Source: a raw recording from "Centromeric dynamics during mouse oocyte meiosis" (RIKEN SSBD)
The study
The collection holds confocal time-lapses on SUMO, PIAS ligases, Sgo2 and PP2A at centromeres, and on centromeric cohesion, in mouse oocytes going through meiosis.

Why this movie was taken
It is one of several recordings of oocytes expressing mNeonGreen-CENP-C. Others in the set express mNeonGreen-PIAS1-CENP-C or dominant-negative PIAS1, so this is probably the comparison without PIAS1 attached, though the record does not say so. Green is mNeonGreen-CENP-C (CENP-C is a centromere protein); magenta is H2B-mCherry (chromosomes). There is one fluorescence panel and no transmitted light. Each frame is a maximum projection of 10 planes 2.7 µm apart, so depth is lost. Pixels are 0.068 µm, the field about 30 µm. The 44 frames, about 20.1 min apart, run from 0 to 862.4 min; 22 are missing and black, so events may fall in gaps. The stage at time 0 and any treatment times are not recorded. Contrast is fixed per channel for this movie, bleaching is uncorrected, and whole-field jumps are probably re-centring.

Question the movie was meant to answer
The record states none; presumably, how do the chromosomes and the CENP-C signal behave over time in an oocyte expressing this fusion?

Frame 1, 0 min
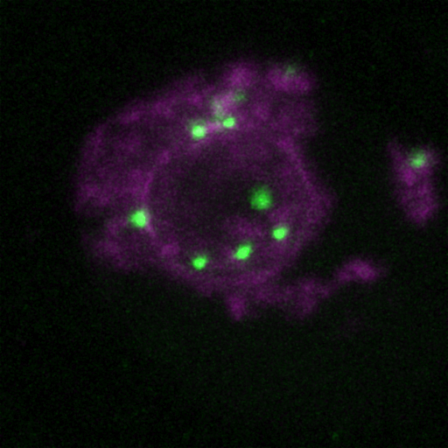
The system is a mouse oocyte in meiosis I, probably still held in prophase arrest with its large nucleus (germinal vesicle) intact. H2B-mCherry marks its chromatin, which at this stage holds 20 bivalents, pairs of homologues joined by crossovers and cohesin. Mouse chromosomes carry the centromere close to one end. mNeonGreen-CENP-C sits on the inner centromere-kinetochore platform, which later recruits the microtubule-binding machinery. When arrest lifts, oocytes normally break down the envelope, condense the bivalents, align them on a spindle and separate homologues, while sister centromeres stay joined. The movie probably tests whether this fusion permits that sequence, as a comparison for tethering PIAS1, a SUMO ligase, to centromeres.

For now the chromatin is decondensed: it forms a diffuse mass wrapping a dark sphere about 10 µm across, almost certainly the nucleolus, with one separate patch further out. No individual bivalents can be resolved. CENP-C is concentrated in about ten spots, several on the nucleolar rim, far fewer than the 40 sister-centromere pairs, so many spots are probably clusters, although some centromeres may lie outside the planes or overlap. One larger, softer CENP-C body projects over the nucleolus; it could be a non-centromeric accumulation. The envelope itself is unlabelled.

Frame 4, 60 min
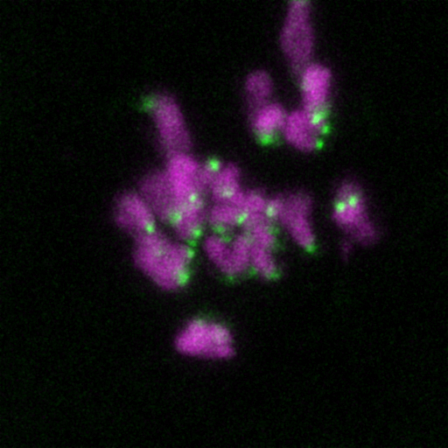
The oocyte has left prophase arrest and is building compact meiosis I chromosomes, most likely because rising Cdk1 activity triggered nuclear envelope breakdown. By 20 min the dark nucleolar sphere has gone, as expected when Cdk1 disassembles the nucleolus, and the chromatin has become a loose network of strands. By 60 min it forms thick, smooth-edged rods and blocks. Their stronger H2B-mCherry signal fits the same DNA packed into less volume, work in which condensins are known to take part.

The centromere clusters also come apart: CENP-C resolves into pairs and short strings by 20 min, about 20 spots in all, then into roughly 30 smaller spots at about half the starting peak brightness, many at chromosome ends, as expected for mouse centromeres. Splitting of clusters explains this better than new loading. The soft body over the nucleolus is no longer recognisable. It may have depended on that compartment, or it may have been an out-of-focus centromere cluster that split with the others.

The bivalents lie in a central clump with several outliers and no plate, so this looks like early prometaphase, although the spindle is unlabelled.

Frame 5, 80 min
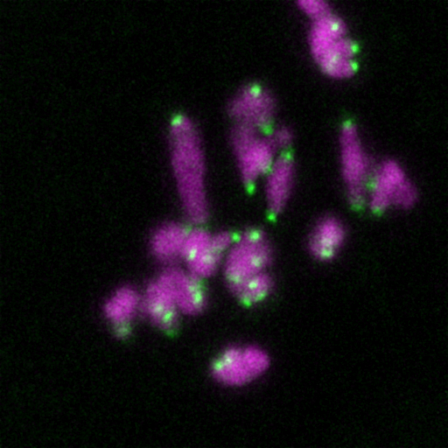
The bivalents are separating from one another and spreading, as expected when microtubules begin to act on them in prometaphase I. The central clump of 60 min has opened into about a dozen separate bodies or small groups with clear gaps between them. Continued condensation probably helps by smoothing and resolving the chromosome surfaces. In other mouse oocytes, a ball of microtubules pushes chromosomes outward at this stage; that is a plausible cause here, but the spindle is unlabelled.

CENP-C now caps the ends more clearly. At least two slender rods carry it at both ends, the arrangement expected of a bivalent whose homologous centromeres point apart while crossovers and arm cohesion hold the middle. Several rods lie roughly parallel, hinting at pulling along a shared axis, although shape alone could produce this look and stable kinetochore attachments usually form later. Other bivalents lie end-on or overlap, and none has joined a plate. The sharper CENP-C spots need not mean new loading, since separation and focus would also sharpen them.

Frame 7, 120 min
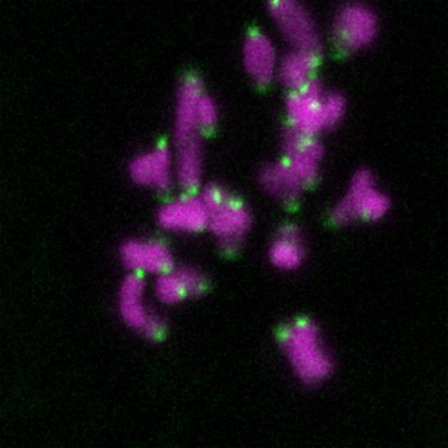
The oocyte is still in prometaphase I: its bivalents are being rearranged relative to one another but not yet gathered into a plate. The lower cluster of 80 min has loosened into distinguishable bodies, while others form an uneven column on the opposite side of a chromatin-poor gap. In other mouse oocytes, chromosomes ride outward over the growing microtubule mass and form a belt around it. The gap could be an early version of that, but the unlabelled spindle and flattened depth leave this a guess.

More bivalents now show CENP-C at opposite ends, including a short oval, a curved body and a long rod about 8 µm in length, which could be two bivalents in line. Their axes still differ. The isolated lower bivalent carries two CENP-C spots about 1.5 µm apart at one end, probably homologous centromeres facing the same way, so it does not look bioriented. Attachments are therefore probably still being made and corrected. No homologues have visibly separated, and CENP-C remains on the centromeres.

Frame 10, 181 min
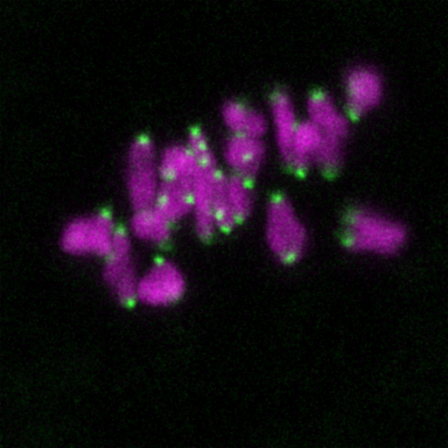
The bivalents are congressing and starting to align together, so the oocyte has moved to late prometaphase I. The two groups separated by a gap at 120 min have merged into an uneven band about 24 µm long. Many bivalents now lie side by side across it, with CENP-C at opposite ends of several rods 4-7 µm long. This shared orientation suggests that homologous centromeres are being pulled toward opposite poles while crossovers and arm cohesion resist, though CENP-C marks position, not attachment or tension. The spindle axis probably runs along these rods.

Alignment is incomplete. Bivalents at the edges tend to point CENP-C inward and their arms outward, as expected if kinetochores contact the spindle while microtubules push the arms away. One outlier still carries two spots about 1.8 µm apart at the same end, so it does not look bioriented; it may not be the one seen at 120 min, given the gap. No homologues have visibly separated.

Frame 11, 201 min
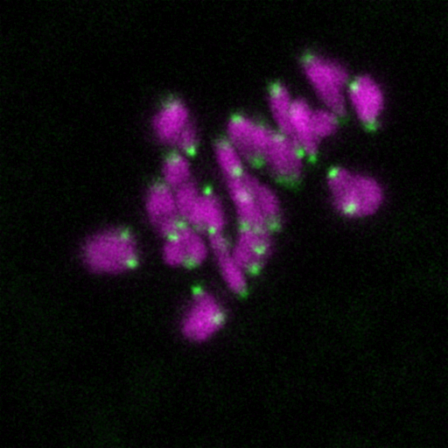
The oocyte remains in late prometaphase I, and its bivalents now appear to be biorienting at the edges of the group before they have gathered into a tight plate. The band is still about 23 µm long, and several bivalents sit staggered toward either presumed pole, so congression has gained little in 20 min.

Orientation has changed more. Three outlying bivalents each carry two CENP-C spots 2.0-2.6 µm apart on the side facing the group, with their arms pointing outward. Each pair lies roughly parallel to the shared axis of the central rods. The uppermost outlier has CENP-C at opposite ends, where one clear spot was visible at 181 min, if it is the same bivalent.

Homologous centromeres are therefore probably being drawn toward opposite poles while arms joined by crossovers trail outward. This weakens the 181 min reading that two spots at one end meant no biorientation; their spacing was already roughly along this axis. No homologues have visibly separated.

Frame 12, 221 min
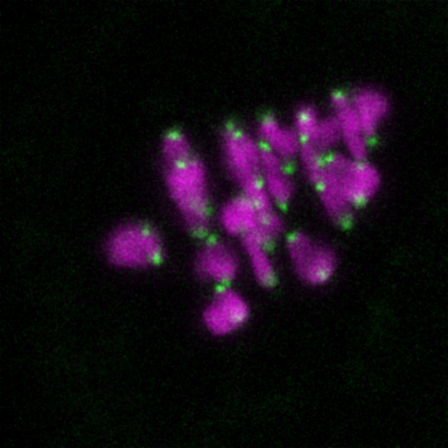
The bivalents are turning onto one shared axis and being drawn into line, so biorientation is now advancing faster than plate formation. Most rods at the centre of the group lie nearly parallel, with CENP-C toward both ends. The CENP-C-bearing ends facing one presumed pole form an uneven row, where they were staggered 20 min ago. Bivalents that had projected furthest toward that pole have probably moved inward by a few micrometres. This fits opposing kinetochore pulls orienting each bivalent while the balance of forces, probably helped by chromokinesin pushing on the arms, centres it.

The other side remains uneven, with several bivalents still outside the line. The band is about 21-22 µm long, barely shorter, so this is still late prometaphase I. Two peripheral bivalents keep their inward-facing CENP-C pairs about 2 µm apart, suggesting their orientation is stable. Homologues have not visibly separated, consistent with crossovers and arm cohesion still holding them.

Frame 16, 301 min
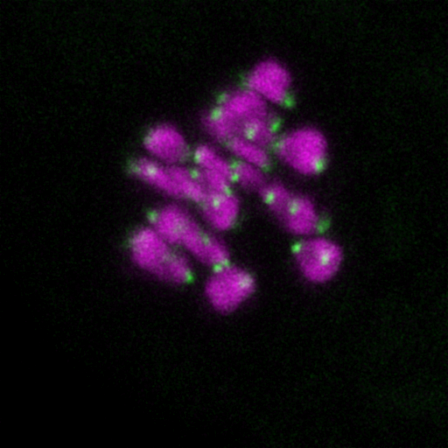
The bivalents have been drawn closer together but not into a plate, so after another 80 min the oocyte is still in late prometaphase I. The group has shortened across the presumed spindle from about 22 to 16 µm, yet it remains about 15 µm deep along the spindle axis, with several bivalents displaced toward one presumed pole beside a chromatin-poor gap.

The shared axis has turned by about 40° in projection; the spindle or the whole oocyte could have rotated. Central rods remain parallel, with CENP-C toward opposite ends. Rounder peripheral bivalents carry CENP-C pairs 2-3.4 µm apart along this same axis, so biorientation appears to have spread or persisted while force balance still fails to centre every bivalent. No homologues have visibly separated, consistent with intact arm cohesion.

The faint cytoplasmic CENP-C background now stops about 8 µm from the group, probably at the oocyte edge. The chromosomes may therefore lie nearer the cortex, although directed spindle migration cannot be inferred.

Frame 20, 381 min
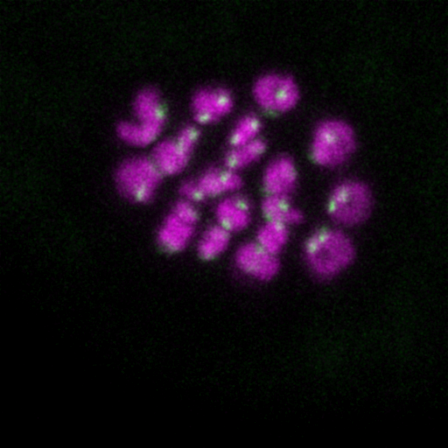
The spindle has probably swung so that we now look obliquely onto the chromosome array, with its bivalents still joined and bioriented. They have opened into a roughly disc-shaped field about 17 by 14 µm, with clear gaps. The shared axis of the CENP-C pairs has turned by roughly 80° in projection.

Most pairs now lie 1-2 µm apart on top of the chromatin, whereas at 301 min many were 3 µm or more apart and reached its ends. Tilt toward the viewer would foreshorten them in this way. A real loss of kinetochore tension could also bring them closer, but would not by itself explain the spread-out array.

About 18-20 bodies can be made out, close to the expected 20 bivalents. Several rounded ones at one edge keep CENP-C facing inward. Nothing suggests that homologues have separated, so arm cohesion probably still holds.

The scatter I read at 301 min as failed congression may partly have been tilt, so the oocyte could be nearer metaphase I than I judged.

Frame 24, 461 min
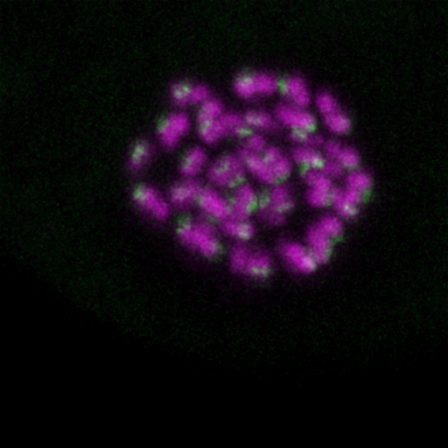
The oocyte has almost certainly entered anaphase I since 381 min: homologues have come apart, and we are probably looking along the spindle at both sets superimposed. Where there were about 18-20 thick bodies, there are now roughly 30-35 slimmer ones, mostly 2-3 µm long, and the rounded 3 µm bivalents at the edge are gone.

The CENP-C pattern is the stronger evidence. About 46 spots have become about 70, close to the 80 sister centromeres of 40 separated chromosomes, and most now sit in tight pairs about 0.5-0.6 µm apart at or near one end of a slim body. About three quarters have a neighbour within 0.75 µm, against about a quarter at 381 min. In another oocyte expressing this fusion, intact bivalents lack this pairing, even when seen obliquely, and it appears once the polar body is out. Tilt alone is therefore unlikely to produce it. Separase cutting arm cohesin, while Sgo2-PP2A protects centromeric cohesin, is the known route to such chromosomes.

The chromosomes form a round field about 16 by 13 µm, without two visible groups. Separation along the viewing axis would hide the gap, as expected from the tilt at 381 min; disordered separation is less likely but not excluded. CENP-C on several edge chromosomes now faces outward instead of inward. Each spot is dimmer, as expected when sister centromeres that shared one spot are resolved, so this does not show loss.

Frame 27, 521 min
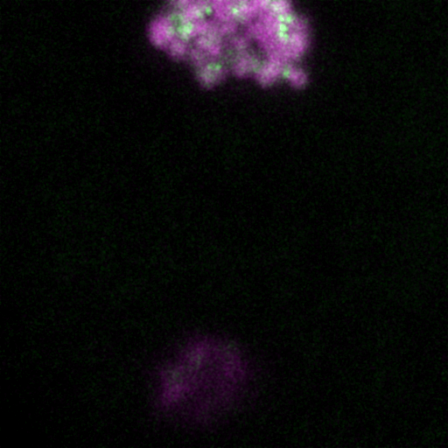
The oocyte has carried homologue segregation far apart: its chromosomes now form two masses whose centres lie at least 23 µm apart, with no chromatin visible between them. Complete clearing of the middle confirms the separation inferred at 461 min and shows that the anaphase spindle carried the sets apart without obvious laggards. The spindle must have turned away from the viewing axis, since the two sets no longer overlap.

The brighter group is crowded, about 11-12 µm wide and cut off by the field edge. CENP-C has changed here: besides centromeric spots, it now coats the whole chromatin mass, three to four times more strongly than at 461 min and about four times more relative to H2B-mCherry. The surrounding cytoplasm is no brighter, so this is not a general rise in signal. The same diffuse coating followed division in another oocyte expressing this fusion. Between the two divisions Cdk1 activity normally dips, and that dip probably lets excess fusion bind chromatin away from centromeres, though nothing here reports Cdk1.

Small close CENP-C pairs and a short string remain, consistent with sister centromeres staying together, though neighbouring centromeres could pair by chance. The other mass is dim, compact and about 6 µm across. It may be the polar-body set lying deeper, so its weak signal does not show lost chromatin or CENP-C. Extrusion itself cannot be seen without a membrane label.

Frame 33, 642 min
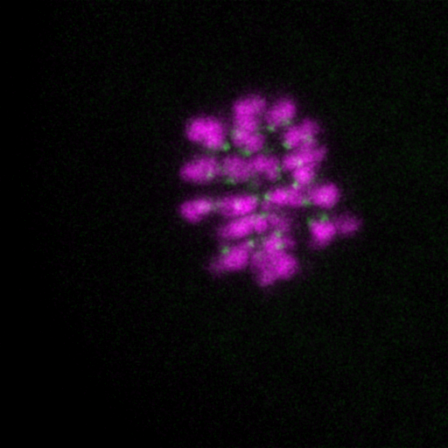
The oocyte has moved on from anaphase I without decondensing its chromosomes, and is now arranging them on what is probably a meiosis II spindle. The crowded mass of 521 min stayed compact until 542 min, but the diffuse CENP-C had already left its chromatin by then, leaving spots again, as expected if Cdk1 activity had recovered. By 602 min the mass had opened into separate chromosomes, which now form a roughly 12 by 13 µm array of about 20 distinguishable bodies, as expected for 20 sister-chromatid pairs. No nucleus re-forms, which fits the renewed Cdk1 activity known to carry oocytes directly into meiosis II.

Many peripheral chromosomes hold CENP-C at their inner ends with arms pointing outward, suggesting that kinetochores engage the spindle while arms are pushed to its rim. One outlier carries two spots about 1 µm apart, probably sister centromeres still joined. The rosette could be a plate viewed along a tilted spindle, so prometaphase II and metaphase II cannot be told apart. CENP-C looks dimmer overall than at 521 min mainly because that diffuse pool has gone; the spots themselves are about as bright as at 461 min. The second set is now outside the imaged field.

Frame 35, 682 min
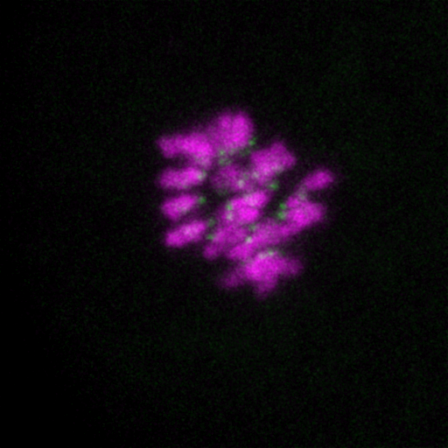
The sister chromatids are probably settling into biorientation on the meiosis II spindle, and no second division has begun. The array is still about 12 by 13 µm, but its chromosomes have rearranged. Three rods along one edge now lie nearly parallel, with CENP-C at or near their inner ends and arms pointing outward.

CENP-C resolves as close pairs about 0.6-1 µm apart on several chromosomes, and at least three pairs share roughly one axis, across the long axis of the nearby arms. That is expected when sister kinetochores face opposite poles while centromeric cohesion, the fraction Sgo2-PP2A protects in meiosis I, holds them together. A pair at the lower edge points differently, and neighbouring centromeres could mimic pairs, so alignment may be incomplete or seen obliquely.

The chromosomes neither separate nor decondense, as expected of approach to metaphase II, where oocytes normally arrest. Arrest itself is not yet shown, and prometaphase II remains possible.

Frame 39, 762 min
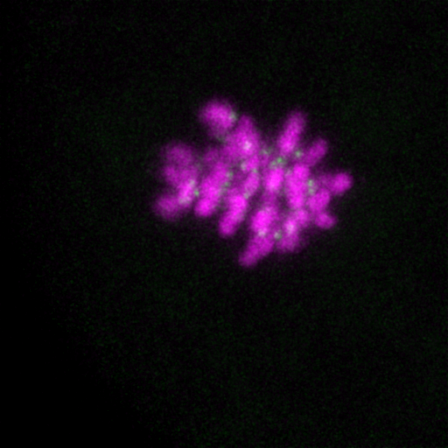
The sister chromatids remain together in meiosis II, and the oocyte keeps rearranging its chromosomes without starting a second division. Over these 80 min they stay condensed in a field about 13-14 by 11-12 µm, hardly changed in overall size, and roughly 20 bodies can still be made out. One chromosome lay clear of the group at 722 min, but no detached one remains now, so it was probably drawn back in.

Many outer chromosomes still point their arms outward and carry CENP-C on the inner side. Close CENP-C pairs, about 0.5-0.7 µm apart, persist, consistent with intact centromeric cohesion. Their axes now differ, however, which weakens my 682 min suggestion of one shared axis. Spindle tilt, rotation or continuing attachment correction could explain this.

About five hours after homologues were first seen apart, the absence of chromatid separation fits the metaphase II arrest normally maintained by Emi2, which inhibits APC/C (PMC11811201). Without a clear plate, delayed prometaphase II remains possible.

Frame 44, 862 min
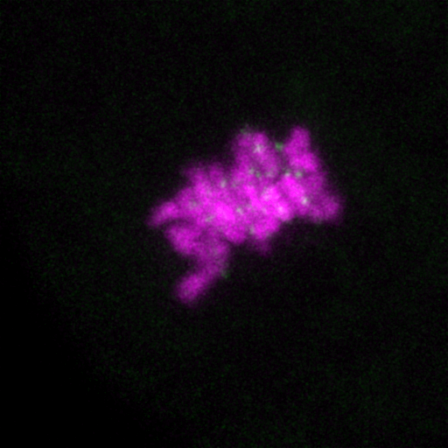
The oocyte is still in meiosis II, and its chromosomes have probably gathered into a more plate-like band without separating their sister chromatids. By 802 min the open field of 762 min had flattened, with thick rods lying parallel across it. By 862 min the band is roughly 13 by 7 µm, tilted and crowded enough that chromosomes can no longer be counted. Congression would do this, but so would rotation of an existing plate toward side view, which also superimposes chromosomes.

The plate is not tidy: one arm projects several micrometres from an end, and CENP-C spots are scattered through the band instead of forming two rows. The clearest close pairs, about 0.6-0.8 µm apart, do not run clearly across it, so biorientation is unproven.

More than six hours after homologues were first seen apart, one undivided, condensed set strengthens the case for metaphase II arrest, with centromeric cohesion probably holding. This fusion therefore permitted homologue separation and meiosis II entry in this oocyte.

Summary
This oocyte went from probable prophase arrest through one meiotic division and then held its chromosomes undivided. At 0 min its chromatin surrounded the nucleolus and its centromeres were clustered. By 20 min the nucleolus had gone, and by 60 min the chromatin had condensed, probably through Cdk1 activation and condensin. From 80 to 221 min bivalents spread, then turned onto a shared axis with CENP-C toward opposite ends, as expected when kinetochores pull homologues apart while crossovers and arm cohesion resist. The group was more compact by 301 min; its opened, rounded layout at 381 min probably reflects spindle tilt. By 461 min slimmer chromosomes carried tightly paired CENP-C spots, so anaphase I was almost certainly under way, seen along the spindle. By 521 min two chromosome masses lay far apart, so arm cohesion had been lost, presumably through separase. CENP-C briefly coated the chromatin then, and was confined to spots again by 542 min. The visible set stayed condensed, opened into about 20 bodies by 642 min, and formed a crowded band by 862 min. Close CENP-C pairs suggest sister centromeres stayed joined, consistent with Sgo2-PP2A protection and then metaphase II arrest.

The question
The movie answers it partly. In this oocyte, fusion expression was compatible with condensation, apparent biorientation (181-301 min), homologue separation (between 381 and 461 min, unmistakable by 521 min) and entry into meiosis II (602-642 min). CENP-C stayed on centromeres throughout, changing from clusters (0 min) to bivalent ends (181 min) to close pairs (461 min onward), with an added diffuse chromatin pool at 521 min. Its spots dimmed when sister centromeres resolved and then held steady, so nothing shows loss. Metaphase II arrest is likely, not proven: no second division was seen by 862 min, and the plate is untidy. One oocyte, without the PIAS1 or uninjected comparison, cannot show that the fusion is harmless or what PIAS1 does.

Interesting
1. At 521 min CENP-C coated the whole chromatin mass, about four times more strongly relative to H2B-mCherry than at 461 min, and this had gone by 542 min. A second oocyte expressing the fusion did the same after its division. A dip in Cdk1 activity between the divisions may let excess fusion bind chromatin. High confidence in the event, low in the cause. Test with a Cdk1 activity sensor, lower expression and endogenous CENP-C staining.

2. Edge bivalents appeared bioriented before the group was compact, with CENP-C inward and arms outward (201-221 min); a similar layout returned at 642 min. Microtubules may push arms outward while kinetochores engage the spindle's surface. Moderate confidence in the arrangement, low in the mechanism. Test by imaging microtubules in 3D and depleting the chromokinesin Kid.

3. CENP-C spots dropped by about a quarter between 381 and 461 min, as they became paired, then stayed level to 862 min while H2B-mCherry remained bright. A single step at anaphase fits two sister centromeres sharing each earlier spot better than steady bleaching or gradual loss. Moderate confidence. Test by summing 3D intensity per sister pair, with bleaching controls and oocytes fixed at each stage.

